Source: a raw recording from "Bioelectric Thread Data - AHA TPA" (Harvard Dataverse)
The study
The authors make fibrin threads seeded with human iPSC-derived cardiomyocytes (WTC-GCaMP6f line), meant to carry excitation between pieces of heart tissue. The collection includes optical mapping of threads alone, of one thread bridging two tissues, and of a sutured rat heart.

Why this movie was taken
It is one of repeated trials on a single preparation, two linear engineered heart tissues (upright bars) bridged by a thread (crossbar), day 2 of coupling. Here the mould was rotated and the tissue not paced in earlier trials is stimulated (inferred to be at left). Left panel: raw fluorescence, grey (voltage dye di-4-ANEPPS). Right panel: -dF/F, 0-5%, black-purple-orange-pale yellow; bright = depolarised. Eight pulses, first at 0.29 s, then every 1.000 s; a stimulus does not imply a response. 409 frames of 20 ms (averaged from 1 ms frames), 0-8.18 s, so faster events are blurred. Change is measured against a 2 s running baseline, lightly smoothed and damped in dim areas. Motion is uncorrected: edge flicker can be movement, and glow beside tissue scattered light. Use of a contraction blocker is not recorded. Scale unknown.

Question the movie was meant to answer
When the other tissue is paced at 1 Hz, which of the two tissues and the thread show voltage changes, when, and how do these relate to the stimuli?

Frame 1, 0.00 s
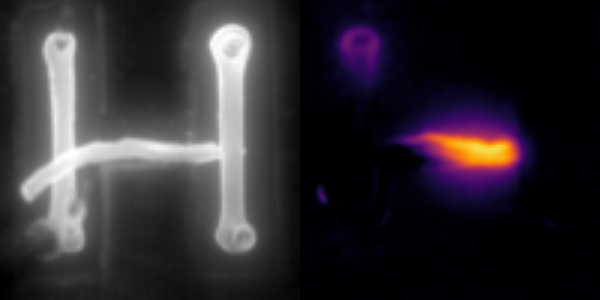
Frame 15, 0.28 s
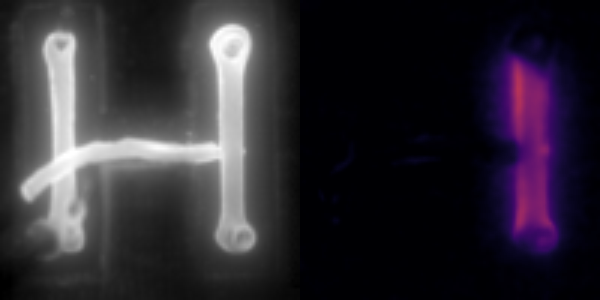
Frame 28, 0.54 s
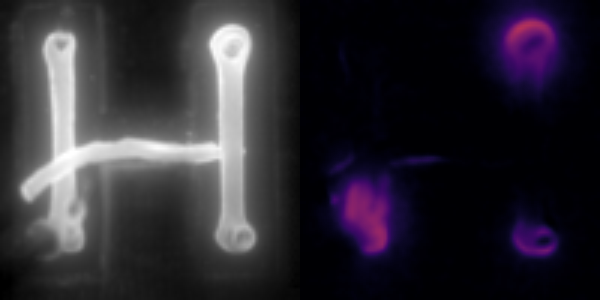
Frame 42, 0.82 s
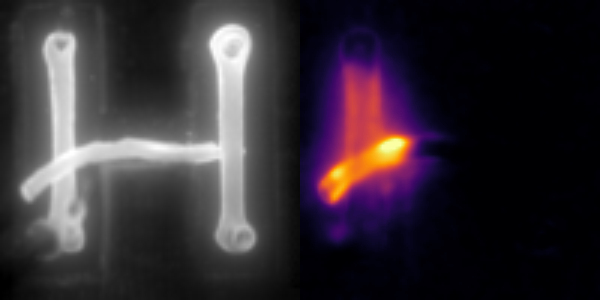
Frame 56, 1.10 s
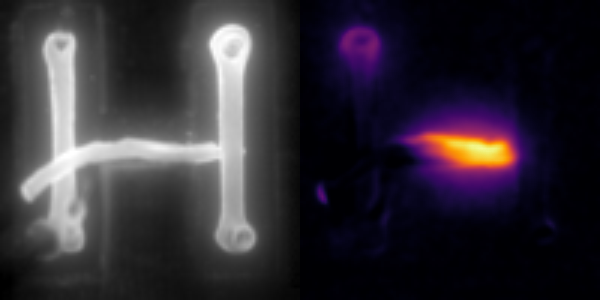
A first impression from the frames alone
The first beat fits the restart of an earlier Wenckebach cycle, suggesting a repeating 5:4 pattern. The thread and left upper end look almost the same at 0.00 and 1.10 s, and the mid-thread kymograph shows the first two beats ending about 1.1 s apart. That matches the interval after the observed pause (mid-thread 4.82 to 5.93 s, 1.11 s) and is longer than the other intervals (1.04-1.08 s). Projecting back, the first beat left the lower end near -0.6 s, about 0.1 s after a pulse expected at -0.71 s if pacing was already running. The inferred cycle is then lags of about 0.1, 0.19, 0.22 and 0.26 s, then a drop. The observed second cycle is 0.12, 0.20, 0.24 and 0.32 s, with the next pulse due at 8.29 s, just after the recording. That pulse would find only about 0.68 s of recovery and should fail. So the beat preceding all listed pulses may be the first of a 5:4 cycle. Pacing before 0.00 s is inferred.

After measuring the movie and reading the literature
First beat fits an earlier skipped-pulse cycle
In lab-grown heart tissue paced once a second, the beat already under way when filming began has the timing of a beat that follows a pause, which suggests that a pulse was skipped before filming, but no complete five-pulse cycle was filmed and none of three repeat trials shows that rhythm.

What counts against the claim comes first. Neither 5:4 cycle is complete on film: one lacks its start, the other its drop. None of 3 sister movies at 1 Hz shows 5:4. The stimulator log before 0.00 s and a longer recording, the two tests that would settle it, are not available.

What is seen is firm. Excitation starts near the lower left end, climbs the left tissue, crosses the thread and enters the right tissue. In 053 the lag from pulse to left-end response grows 0.199, 0.228, 0.267 s, one pulse gets no response, and it restarts at 0.125, 0.198, 0.241, 0.319 s: a Wenckebach pattern. At 1 Hz, 4 of 4 dropped pulses leave the lower left tissue silent (at most 0.03% in raw signal), against 1.32-1.55% for all 28 captured ones. So these drops happen at or before the left tissue, not in the thread. Whether the electrode failed to excite or a hidden path blocked is untested.

The beat already in the thread at 0.00 s ends there 0.871 s after a slot at -0.71 s. Only the post-pause beat shares that phase (0.871); the others lie at 0.997-1.080 s. The raw panel, free of the running baseline, agrees. So do arrival in the right tissue and the lag of the next beat, 0.199 against 0.198 s. Some delays separate poorly, such as thread to lower right post (100, 97 and 103 ms for beat 0, p5 and p1), and raw right-post delays were unusable. First-frame bias is 6-20 ms, too small to make the match.

The sister movies act as controls: beat 0 is post-pause in type in 2 of 2 movies with drops and ordinary in 2 of 2 without. All are trials of one preparation.

The cause of the pause is inferred. A failed pulse at -1.71 s fits best (about 65%), giving a 5:4 cycle. A train that began at -0.71 s would look much the same, and both dropping movies open with such a beat. A spontaneous beat is unlikely.

The lag curve predicts failure of the pulse after p8 (0.681 s of recovery, when 0.733 s failed), but the curve moves between trials: 0.759 s fails in 052 and captures in 053. 'Repeating 5:4' is therefore untested as a lasting rhythm. Stimulus strength, contact or warm-up could explain the change.

No source paper was found and the record is silent on drops. The nearest paper opened, PMC12900431, already shows N:M locking in paced human iPSC-cardiomyocytes. What is left is a new setting for a known rhythm, and a caution when scoring thread coupling.

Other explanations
1. The pulse at -0.71 s was the first of the train, so beat 0 follows rest (about 25-30%). For: both movies with drops (2 of 2) open with a post-pause-type beat, roughly a 1 in 8 coincidence given captured beats; right-side delays drift up and restart in each of 054 and 055 (lower right post 1.117 to 1.145 and 1.115 to 1.143), so something restarts per recording, though light or baseline could do this. Against: in 054 and 055 beat 0 shows ordinary downstream timing, not the roughly 50 ms earlier arrival expected after a pause, so a conducted beat came about 1 s before. This is not shown for 052 and 053.
2. Spontaneous beat (under 5%). The unpaced preparation beats irregularly (034). Against: the opening beat fits the same pulse slot in 4 of 4 1 Hz movies.
3. Edge, baseline, averaging or excerpt artefact (under 5%). Against: raw traces agree and bias is 6-20 ms against 125 ms. The recording's limits do remove the pulses that would decide between the main explanation and rival 1.
4. Resetting of a spontaneous oscillator in the left tissue, or block between an unseen electrode and the tissue, as the cause of the Wenckebach lags: untested.

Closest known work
Nearest opened: PMC12900431 (passages). Paced human iPSC-cardiomyocyte spheroids show repeating N:M locking, explained by a phase-resetting map. Same: human iPSC cardiomyocytes giving N:M responses to periodic stimuli. Differs: optogenetic pacing of spontaneously beating spheroids, no bridging thread, and no growing pulse-to-response lag before a dropped beat in the passages read. 
PMC9319595 (passages): stimulus-to-QRS interval grew from 252 to 456 ms at 90 per minute in one patient. Same: growing lag after an artificial pulse. Differs: clinical, attributed to the AV node.
PMC6004416 (not opened; abstract start): stem-cell cardiomyocytes on fibrin microthreads; no Wenckebach in what was seen.
Left as new: only the setting, a thread-bridged tissue pair whose capture ratio differs between trials at 1 Hz. Wenckebach from slow recovery of excitability is textbook knowledge, recalled and not opened.

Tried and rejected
Linear detrending of smoothed raw traces gave shifted edge beats (054 beat 0 lower-post delay 177 against 155-160 ms for p1-p3; 053 beat 0 136 against 108 for p5), so raw right-post delays are not used and count as unsupportive. The raw phase of the thread beat was re-tested unsmoothed with three detrend orders and agrees. Smoothed left-top delay: no usable beat-0 value in 053, and 161 against 144-146 ms in 052, which looked contrary; 054 showed an edge bias of about +14 ms, and unsmoothed values are 148 against 136-139. Right-tissue beat width does not separate post-pause beats. Whole-right-side templates match every beat similarly (in 053 rms 4.85-6.91, the p5 match 5.59 is not the best). Rtop p6 in 052 was a mis-detected crossing and is ignored. 1.5 Hz (056): both left-end regions show 12 rises and the thread 10, so drops there are first seen in the thread; one movie, not used in the claim.

